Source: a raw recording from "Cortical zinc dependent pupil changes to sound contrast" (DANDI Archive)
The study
Awake head-fixed mice hear background sounds (dynamic random chords) of equal mean level but low or high contrast (narrow or wide spread of sound levels) while auditory cortex is imaged and the pupil filmed. Zinc signalling is tested with the extracellular zinc chelator ZX1 or ACSF vehicle, and with mice lacking the zinc transporter ZnT3.

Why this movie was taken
It is one of many trials, not chosen for what it shows; here a ZnT3 wild-type female, 44 days old, at baseline before any chelator. Right auditory cortex, two-photon, 5 frames/s, 170 frames, 0 to 33.8 s. Viral GCaMP6f (CaMKII promoter, mainly excitatory neurons) brightens as calcium rises with firing. Left: fluorescence. Right: dF/F against each pixel's 25th percentile in the clip, -14.0% (black) to +87.3% (white); field-wide mottling there can be depth shift, not firing. No sound 0-4 s; low contrast (50-60 dB) 4-14 s; high contrast (40-70 dB) 14-24 s; no sound after 24 s. Authors' motion correction; three-frame smoothing; borders cropped. No scale; may be rotated or mirrored; eye not shown.

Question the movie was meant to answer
Does fluorescence in auditory cortex change with sound onset, the contrast switch or sound offset, and in which cells, if any?

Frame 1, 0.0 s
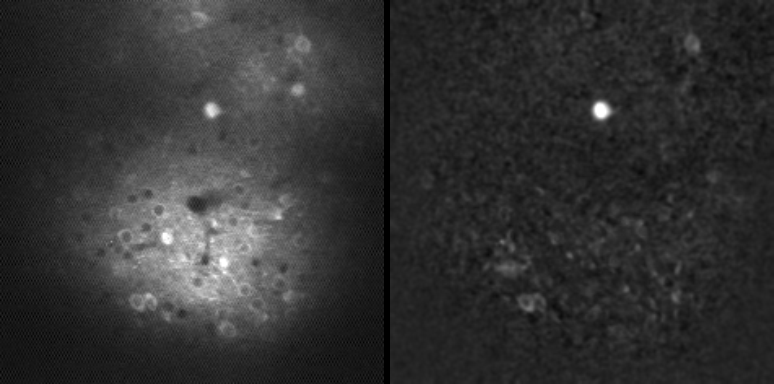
The excitatory neurons of auditory cortex sit here in a felt of dendrites and axons, the neuropil. Many labelled somata appear as rings because GCaMP6f normally stays out of the nucleus; round dark gaps among them are probably unlabelled cells, and the larger dark spot with a thin branch is probably a blood vessel. Sound reaches these cells through thalamic and local cortical input. Firing opens voltage-gated calcium channels, and GCaMP6f reports the calcium over hundreds of milliseconds, so single spikes blur together. In other work, cortical neurons adjust their gain to sound contrast, and synaptic zinc released from ZnT3-loaded vesicles shapes that gain. This wild-type mouse has ZnT3 and has received no chelator, so the trial samples the intact circuit.

No sound is playing, yet the cortex is not silent. One isolated soma above the dense patch is far above its own low level, so it is probably firing spontaneously or still clearing calcium from an earlier burst. A pair of adjoining ring-shaped cells and a nearby stretch of neuropil are mildly raised. Two filled, bright cells within the patch barely register in dF/F, so their brightness is probably heavy indicator expression or lastingly high calcium rather than a transient now. Most other neurons lie near baseline.

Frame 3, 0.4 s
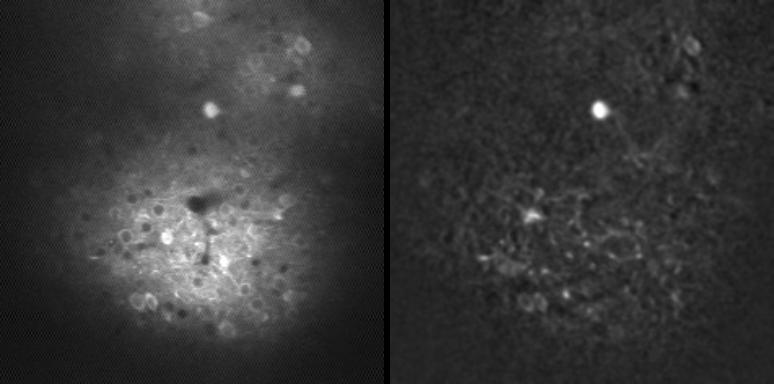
Still in silence, excitatory neurons in the dense patch brighten together. The patch neuropil gains about 4% dF/F from 0.0 to 0.4 s, and thin branching processes, scattered puncta, a beaded thread at the patch's outer edge and one wedge-shaped body near its upper left edge rise with it. Because nearly the whole patch and the field above it brighten, dendrites, axons and boutons are probably filling with calcium during a shared volley, which is common in awake cortex. It comes just after recording starts, so the scanner's noise may have helped trigger it; galvanometer scanners do make sound (PMC9010453), but nothing here tests that.

The tissue probably also shifts slightly in depth. The fluorescence image shows finer fibres and ring outlines, including a ring-shaped cell beside the vessel that was faint before, and cells near the top right carry paired light and dark edges. A shift alone would brighten some places and darken others. The wedge is the best candidate for a strongly firing cell, rising from near zero to about 50% by 0.4 s.

The isolated soma stays far above its low level, which favours continued firing or slow clearance over one brief spike.

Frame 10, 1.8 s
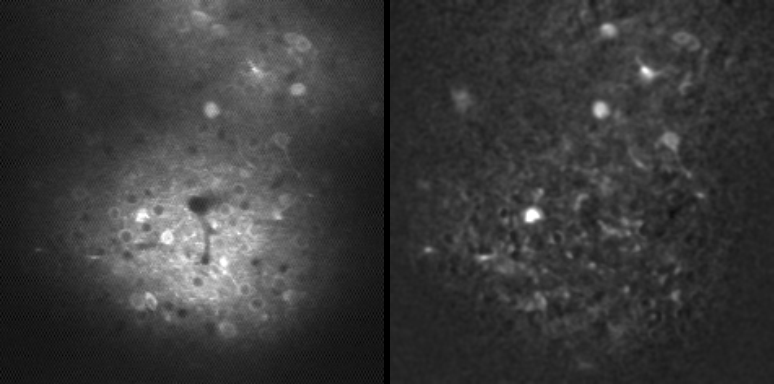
The silent cortex stays active as a population, and a second group of neurons joins it. The neuropil rise reaches about 7% by 0.6 s and holds there, while the wedge-shaped body climbs to strong dF/F by 0.6 s and stays for over a second. GCaMP6f would largely decay in that time after one brief burst, so repeated spontaneous firing is likely. The beaded thread at the patch's edge stays bright with it. The isolated soma dims steadily, as a neuron would while its firing slows and calcium is pumped out.

A short branched process above the patch peaks near 0.8 s and fades by 1.4 s. Beside it, a soma and its tapering dendrite emerge by 1.2 s and keep rising. Between about 1.4 and 1.8 s, a spiky body in the upper cluster brightens abruptly, and a rounder soma, one of a ring-shaped pair and a separate soma on the far side of the field start to rise within a few hundred milliseconds of it. Such close onsets suggest neurons recruited together, though chance is possible.

Tissue movement is a weaker rival here, because cell outlines in the patch change little from 0.8 to 1.8 s.

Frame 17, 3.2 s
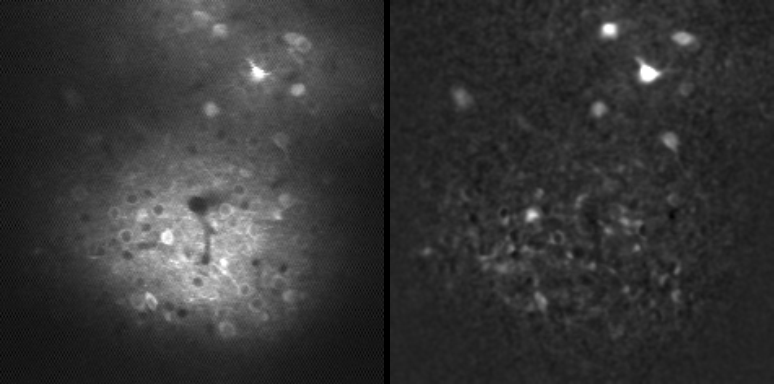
Still without sound, the group of excitatory neurons recruited near 1.6 s peaks together, and the shared activity then ebbs. The spiky cell in the upper cluster rises steeply from 1.8 to 2.2 s, its soma and short dendrites both filling with calcium, and stays at the dF/F ceiling through 3.2 s. GCaMP6f should have dropped clearly within that second after one brief burst, so the cell probably keeps firing. A rounder soma above it reaches about 80% by 2.4 s, one of the ring-shaped pair peaks near 54%, and the soma on the far side of the field near 32%, all between about 2.4 and 2.8 s.

The neuropil, which pools many dendrites and axons, stays near 7% until 2.4 s and falls to about 4% by 3.2 s, as expected if the volley wanes. The wedge-shaped body in the patch fades slowly from about 2.0 s and faster after 2.8 s while its brightly filled neighbour holds steady. The isolated soma keeps dimming. The soma with the tapering dendrite peaks near 2.2 to 2.4 s, then declines along with nearby processes and puncta.

Ring outlines sharpen within the patch by 3.2 s, so a small depth shift may contribute.

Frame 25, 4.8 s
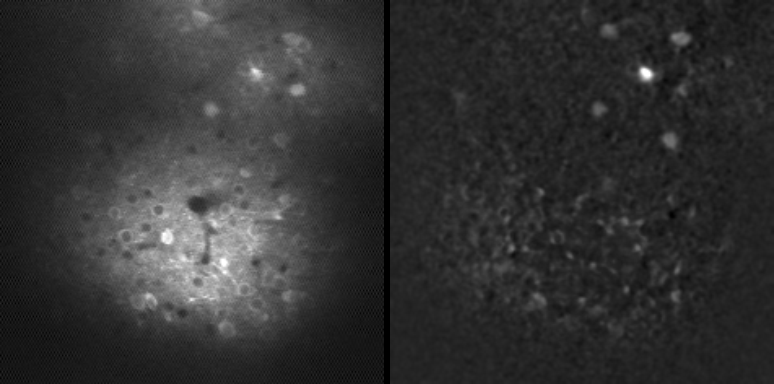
The low-contrast sound starts at 4.0 s, and at most a weak, brief shared rise accompanies it. Neuropil in the patch gains about 2% dF/F between 3.6 and 4.0 s and has lost it by 4.6 s. In the same moment the soma with the tapering dendrite climbs from about 28 to 48%, its dendrite standing out, one of the ring-shaped pair rises slightly, and the fading round soma and wedge-shaped body pause in their decline. Sound input arriving together at several neurons could do this, but the rise is already visible at 3.8 s, more than the smoothing should produce. The patch also mottles and the vessel darkens then, so tissue movement in depth probably explains some of it.

Several active cells then quieten. The round soma falls sharply from about 4.0 s to weak dF/F, and the wedge-shaped body nears baseline by 4.6 s, as expected if firing stops and calcium is cleared. The spiky cell loses its visible dendrites while its soma stays very bright, so calcium is probably falling in its thin processes first, or they are leaving focus. Sound-evoked suppression could contribute, but these could equally be spontaneous bursts ending.

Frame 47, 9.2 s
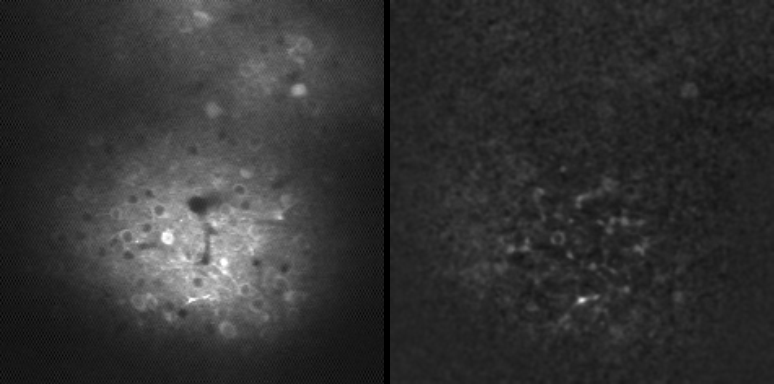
During the low-contrast sound, the excitatory neurons outside the dense patch go quiet almost together. The spiky cell drops sharply between 4.8 and 5.6 s, then tails off until about 7.8 s. That is slower than GCaMP6f clears after a single burst, so its firing probably tapers. Its neighbours and the isolated soma also fade by 7 to 8.4 s. Sound-driven inhibition or adaptation could produce this, but so could waning spontaneous activity or a slow focus drift, and one trial cannot separate them.

In the patch, processes and puncta strengthen at 5.6 to 6.2 s, weaken at 7.0 s and partly return by 8.4 s. The brightly filled cell turns from ring to disc and back in step, as if the plane moves through and off its GCaMP-free nucleus, so depth movement is likely.

A branched process low in the patch behaves differently: it emerges by 5.6 to 6.2 s and persists through 9.2 s, suggesting sustained dendritic calcium, though it too could have moved into focus.

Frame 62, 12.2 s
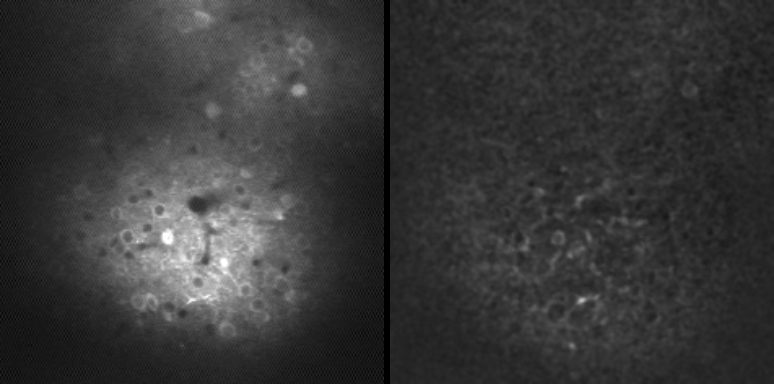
The excitatory neurons stay quiet through most of the late low-contrast sound, until a brief shared brightening near 12 s. From 9.2 to 11.8 s no soma shows a clear rise and fall of calcium, and the spiky cell and its neighbours remain near their own low levels. This could mean sparse firing in an adapted network, but GCaMP6f at this sampling rate would miss isolated spikes in many cells.

The same processes and puncta in the patch persist with little change in shape through 11.6 s. The branched process keeps its form for over 6 s since it appeared, weakening slowly, which fits a structure held in focus at least as well as sustained dendritic calcium.

At 12.0 to 12.2 s the neuropil rises by about 5% dF/F across the whole patch and more weakly above it, and curved fibres and ring-shaped cell outlines stand out. The fluorescence image keeps the same cells, rings and vessel outline, so movement explains this poorly. A short volley of synaptic input and firing, filling many dendrites, axons and ring-shaped somata with a little calcium, fits better. It comes eight seconds into the sound, so a particular run of chords or spontaneous activity could have driven it.

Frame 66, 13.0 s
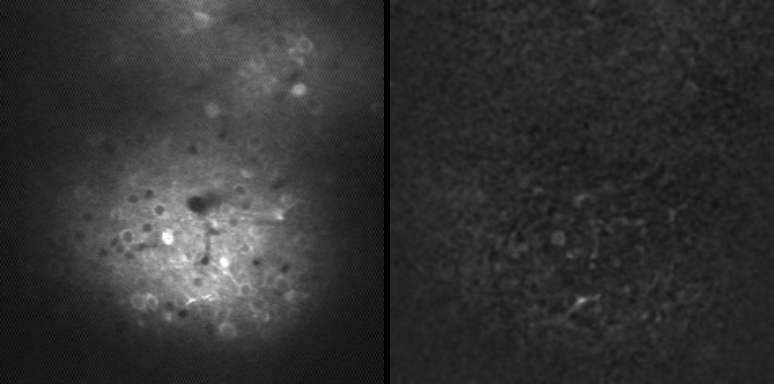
The shared brightening in the patch decays and the excitatory neurons fall quiet again as the low-contrast sound nears its end. Neuropil drops from about 7% dF/F at 12.4 s to under 3% by 13.0 s, and the curved fibres, the ring outlines and a small extra glow in one brightly filled cell fade with it. A fall over several hundred milliseconds is what calcium clearance and GCaMP6f decay would give after one brief volley. The same cells and vessel stay in the plane, so the close step between separate fibres and cells probably reflects common input ending rather than tissue moving away and back.

The branched process low in the patch holds its shape to 13.0 s while dimming slowly, and its lower arm stands out better as the neuropil around it darkens. No single soma shows a strong rise in this interval.

This quiet state, one second before the contrast switch, is the baseline against which any response at 14 s must be judged. The volley just before it shows that the network can brighten together while the sound's statistics stay the same.

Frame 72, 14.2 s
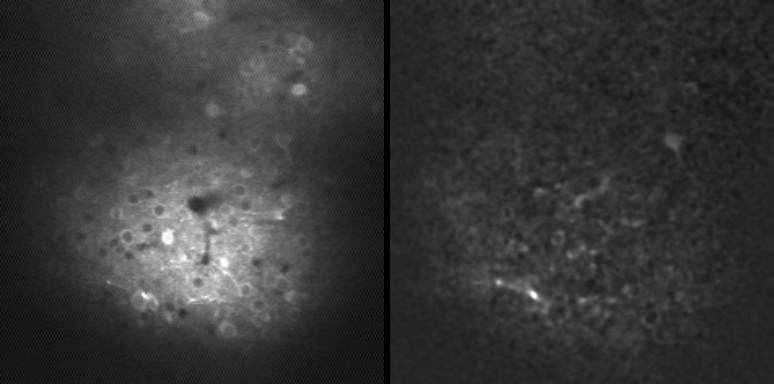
Around the switch to high contrast at 14.0 s, the cortex brightens both as a population and in a few single structures. Neuropil across the patch gains about 5% dF/F between 13.4 and 14.2 s, as expected if more synaptic input and firing fill many dendrites and axons with calcium. In mouse visual cortex such neuropil responses are more reliable than those of neighbouring somata (PMC5519560). A beaded process at the lower edge of the patch appears in dF/F at 14.0 s and strengthens sharply by 14.2 s along its length, and a soma above the patch rises with its tapering dendrite to about 18%. That soma also brightened at sound onset and in silence.

Louder peaks in the high-contrast chords could drive this, but about a third of the neuropil rise is already present at 13.8 s, more than three-frame smoothing explains, and a similar rise came near 12 s without any switch. Coincidence therefore remains possible.

From 13.4 to 13.8 s, the vessel darkens as puncta and rings sharpen, probably through movement in depth. That pattern relaxes as the new signals grow, which favours calcium. The older branched process loses its lower arm by 13.4 s and then dims.

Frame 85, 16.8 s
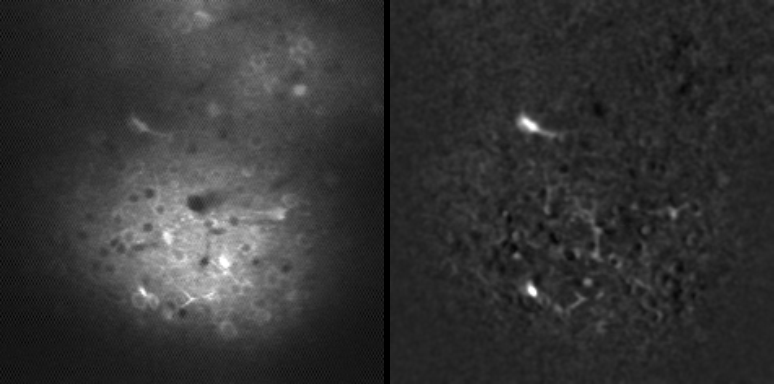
In the first two seconds of high contrast, the neuropil stays raised and one excitatory neuron at the upper edge of the patch fires strongly. Patch neuropil holds at 7 to 8% dF/F from 14.2 to 16.4 s, even as cell outlines shift slightly at 15.4 s, so sustained activity is likely, though a changed plane cannot be excluded. The neuron's elongated body and branching process, with a thin arm descending into the patch, appear together between 15.6 and 16.0 s. Vessel and ring cells barely change, so this is the clearest single-cell calcium transient since the sound began. The arm is near full strength at 16.0 to 16.2 s while the body climbs until 16.6 s, probably because thin processes fill faster for their volume. The delay argues against a direct response to the switch; a later chord or spontaneous bursting could explain it.

The soma with the tapering dendrite fades by 15.0 s, and most of the beaded process too, leaving one compact bright spot, perhaps a small body or thick dendrite, still raised.

At 16.6 to 16.8 s the tissue shifts in depth: neuropil drops by about 5%, the brightly filled cell shrinks, the vessel's branch fades and the older branched process changes shape and weakens. Loss of the descending arm is therefore probably focal.

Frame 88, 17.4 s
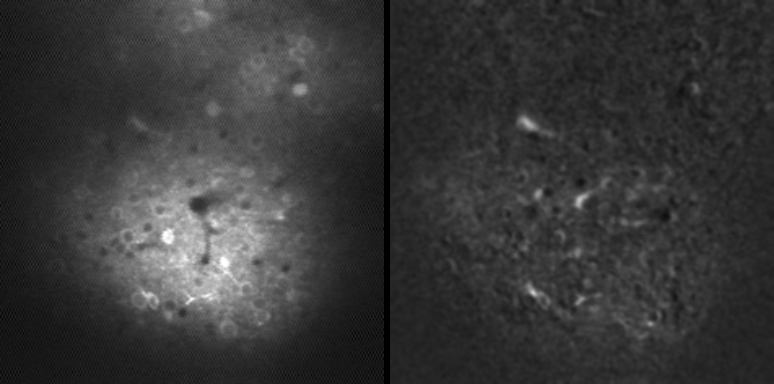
The neuron at the upper edge of the patch is winding down two to three seconds into the high-contrast sound. Its body and process dim steadily, from about 66% dF/F at 16.8 s to 40% at 17.4 s, a pace GCaMP6f clearance could produce once firing stops, although the tissue is also moving in depth. Body and process fade together, so the decline does not separate calcium removal from loss of focus.

The compact spot at the lower edge of the patch drops too and thins into a streak as a ring-shaped neighbour sharpens beside it. Focus therefore probably contributes to its loss.

A bright hook on the margin of the blood vessel, lost at 16.8 s, is back by 17.2 s and stronger by 17.4 s. It was present in dF/F before the shift, and the vessel's branch darkens again and the brightly filled cell widens as it returns. The plane is therefore probably moving back and bringing the same process or strip of neuropil into view, not revealing a newly active cell. Patch neuropil recovers from about 3 to 8% in the same step, so most of that rise is probably focal as well.

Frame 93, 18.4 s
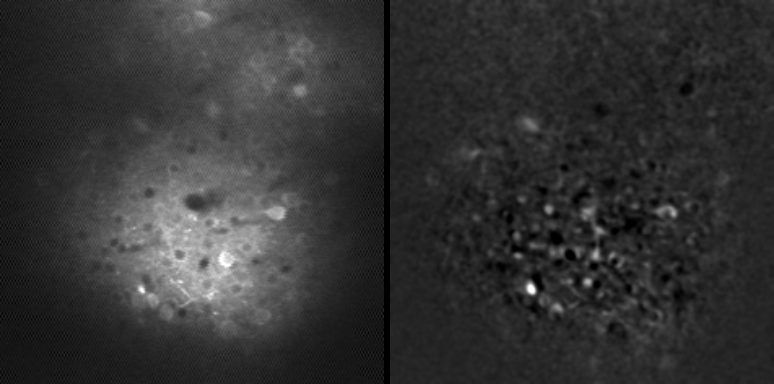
The cortex moves in depth from about 17.8 s, abruptly by 18.4 s, and this hides most of what its neurons may be doing four seconds into high contrast. One brightly filled cell vanishes while the other widens, a large soma with its dendrite fills out at the patch's edge, and the vessel's branch fades. The vessel's track brightens in dF/F as many small spots go dark, as expected when a different layer of cells and neuropil enters the plane. The mouse probably moved: the pupil record widens from 103% of its pre-sound mean at 16 to 18 s to 123% at 18 to 20 s, and in mice body twitches are followed by pupil dilation (PMC13326863).

Just before the largest shift, neuropil brightens to over 10% dF/F at 17.6 to 17.8 s, most along the lower edge, where curved fibres rise and then fade by 18.4 s. Arousal or movement-related input could fill these processes with calcium, but outlines are already changing, so focus remains a rival.

The compact spot at the patch's lower edge becomes intense as its ring-shaped neighbour fades, which suggests a focal cause, though added firing cannot be excluded. The neuron above the patch keeps dimming.

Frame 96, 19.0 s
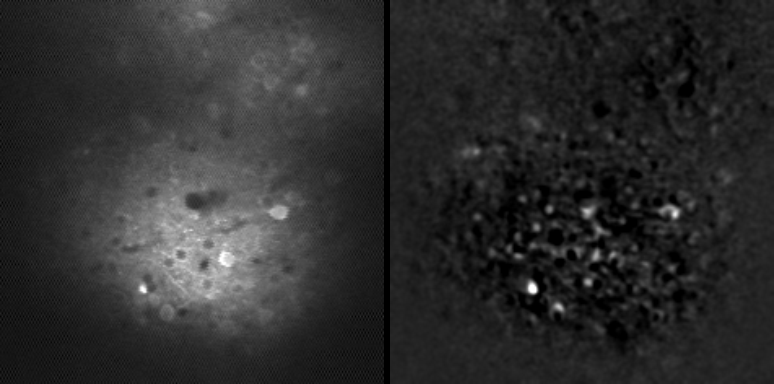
The cortex has not returned to its earlier depth; the displacement deepens nearly five seconds into high contrast. By 18.8 s it reaches the upper cluster, where ring-shaped outlines emerge in fluorescence while dF/F breaks into dark spots and the cluster's brightest soma weakens. Neuropil across the patch darkens by 19.0 s, and the curved fibres and several ring cells at its lower edge fade together. A drop in synaptic drive could dim neuropil, but would not redraw cell outlines, so a new plane is the better explanation.

The large soma at the patch's edge fills out as the plane probably cuts more of its body, so its dF/F rise is poor evidence of firing. The compact spot stays at the dF/F ceiling while neighbouring rings fade. Lasting calcium is possible, but so is a bright cell held in focus. The neuron above the patch is almost back to baseline, consistent with calcium clearance plus focal loss. No sound response can be read here.

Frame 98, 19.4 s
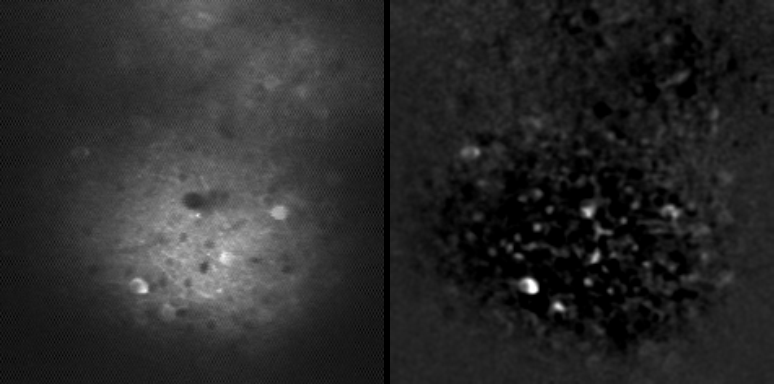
The imaging plane is still moving through the tissue, with the largest change between 19.2 and 19.4 s, and it now reveals what the compact spot at the patch's lower edge is. The spot opens into a broad crescent around a darker centre, as a GCaMP-filled soma would when the plane moves from its edge towards its nucleus. My earlier suggestion of a small body or thick dendrite is therefore probably wrong. Its enlarged dF/F area shows more of the cell in focus, and extra firing cannot be judged.

A ring-shaped cell outside the patch also sharpens, while the remaining brightly filled cell in the patch shrinks and rings in the upper cluster blur. Neuropil dims across the patch to below its low level. Falling synaptic drive could contribute, but so many outlines changing together favours displacement. Nothing here can be assigned to the high-contrast sound, now over five seconds old.

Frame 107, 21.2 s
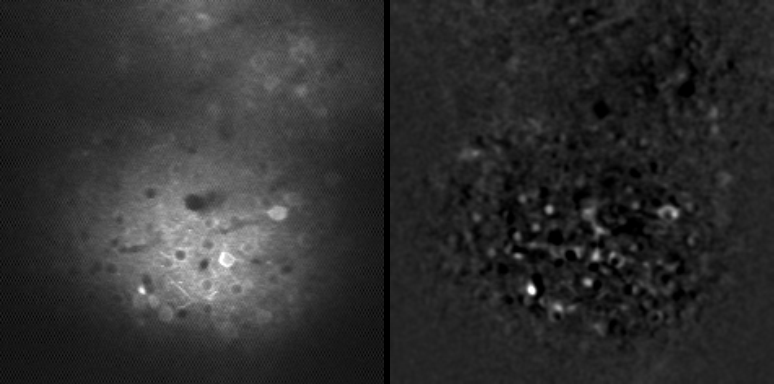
The tissue is moving back towards its earlier depth, so most recovery seven seconds into high contrast probably reflects the plane, not renewed firing. Neuropil in the patch is darkest around 19.6 s, recovers sharply from 20.0 to 20.4 s, holds to 20.8 s, then recovers again by 21.2 s. Cell outlines change in the same steps, which a rise in synaptic drive would not explain.

The crescent-shaped soma at the patch's lower edge closes back to a compact spot by 20.4 s. This reversal supports the reading of one filled cell cut near its edge; its persistent dF/F could still include raised calcium. The bright cell in mid-patch returns by 20.4 s and shows a ring around its darker nucleus by 21.2 s, while the ring cell outside the patch fades and upper-cluster rings sharpen.

A straight process, probably a dendrite, appears at 20.0 to 20.4 s and is largely lost from dF/F by 21.2 s. It tracks the displacement, so it is weak evidence of firing.

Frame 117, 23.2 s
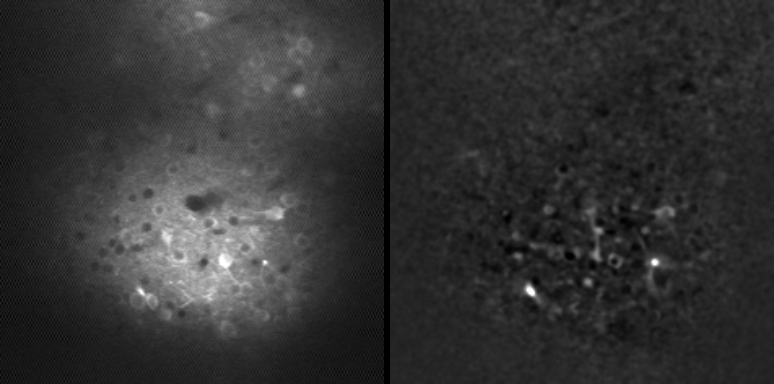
A thin excitatory process near the patch's outer edge fires more than eight seconds into high contrast. A small spot emerges by 22.6 s, strengthens by 22.8 s and nears the dF/F ceiling by 23.0 s, holding to 23.2 s, while a straight thread and a curved arm brighten from it. One branching dendrite filling with calcium fits best, the spot being its thickest part or a stretch running through the plane. The rise outlasts the smoothing blur, suggesting several spikes or a sustained dendritic event. Neuropil mottling eases as it grows, so focus alone is a weaker explanation. It comes too long after the switch, and before sound offset, to be tied to either; a chord or spontaneous firing remains possible.

The filled cell at the patch's lower edge dims by 21.6 s, then recovers by 22.6 s. At 23.2 s the neuropil again resembles 21.6 s, yet this cell is much brighter and shows a tail. Renewed calcium may therefore contribute, although the plane need not match exactly. The upper cluster stays quiet.

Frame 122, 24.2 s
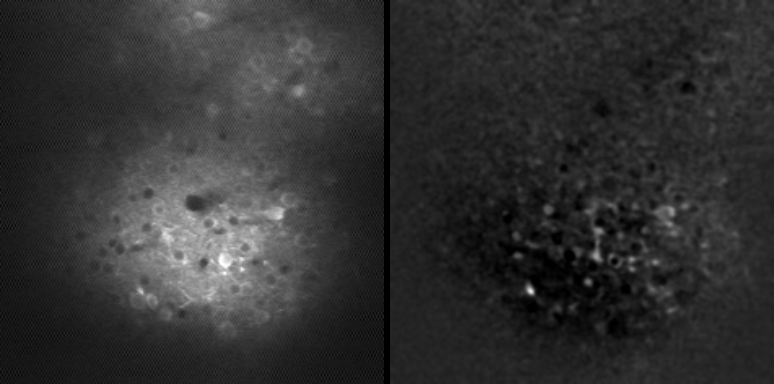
The thin process near the patch's outer edge winds down as high contrast ends. Its spot, thread and curved arm dim from 23.4 s; the thread and arm are almost gone by 24.2 s and the spot is down to about a third of its peak, a pace GCaMP6f clearance could produce once spiking stops. The fading starts while neuropil mottling is easing, which supports a real calcium event. Its later loss overlaps renewed tissue movement, so focus may speed it.

Sound stops at 24.0 s, but no soma shows a clear offset response by 24.2 s. Neuropil on one side of the patch darkens from about 23.6 to 23.8 s and strongly by 24.0 s, while the opposite margin brightens slightly. Less synaptic drive could contribute, but the early start, uneven pattern and fading vessel branch favour displacement, perhaps with tilt.

A row of puncta beside the bright mid-patch cell emerges during this shift, from a hint at 23.8 s. Boutons or dendrite pieces could be filling with calcium at offset, but they could equally be entering focus. The filled cell at the lower edge dims and shrinks.

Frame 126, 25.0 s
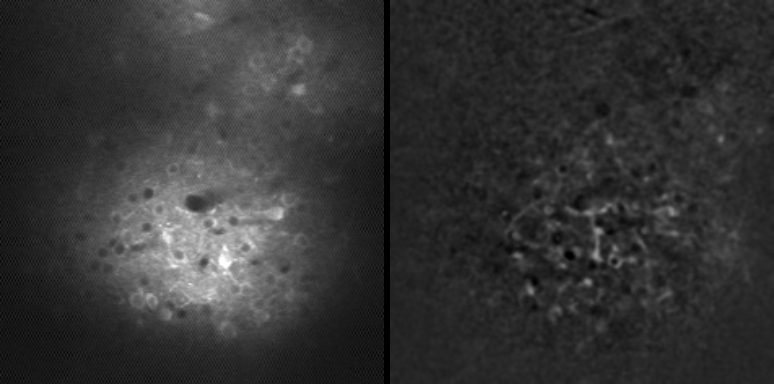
One second after sound offset, the excitatory neurons show no clear shared offset response: no soma rises sharply, and the main change is that neuropil recovers. It brightens back towards its low level from 24.4 s, most evenly by 25.0 s. Returning synaptic drive could do this, but recovery of the same side that darkened before offset favours tissue settling back.

The filled cell at the patch's lower edge keeps dimming, which fits calcium clearance or focal loss. The puncta beside the bright mid-patch cell also weaken, so they were more likely passing through focus or briefly active than firing steadily after offset.

A long, thin arc and a process along the vessel's margin are hinted at by 24.8 s and clear at 25.0 s. Dendrites or axons could be filling with calcium, but the vessel's lumen darkens beside the process and a paired light-dark streak appears far outside the patch, so another displacement is likelier.

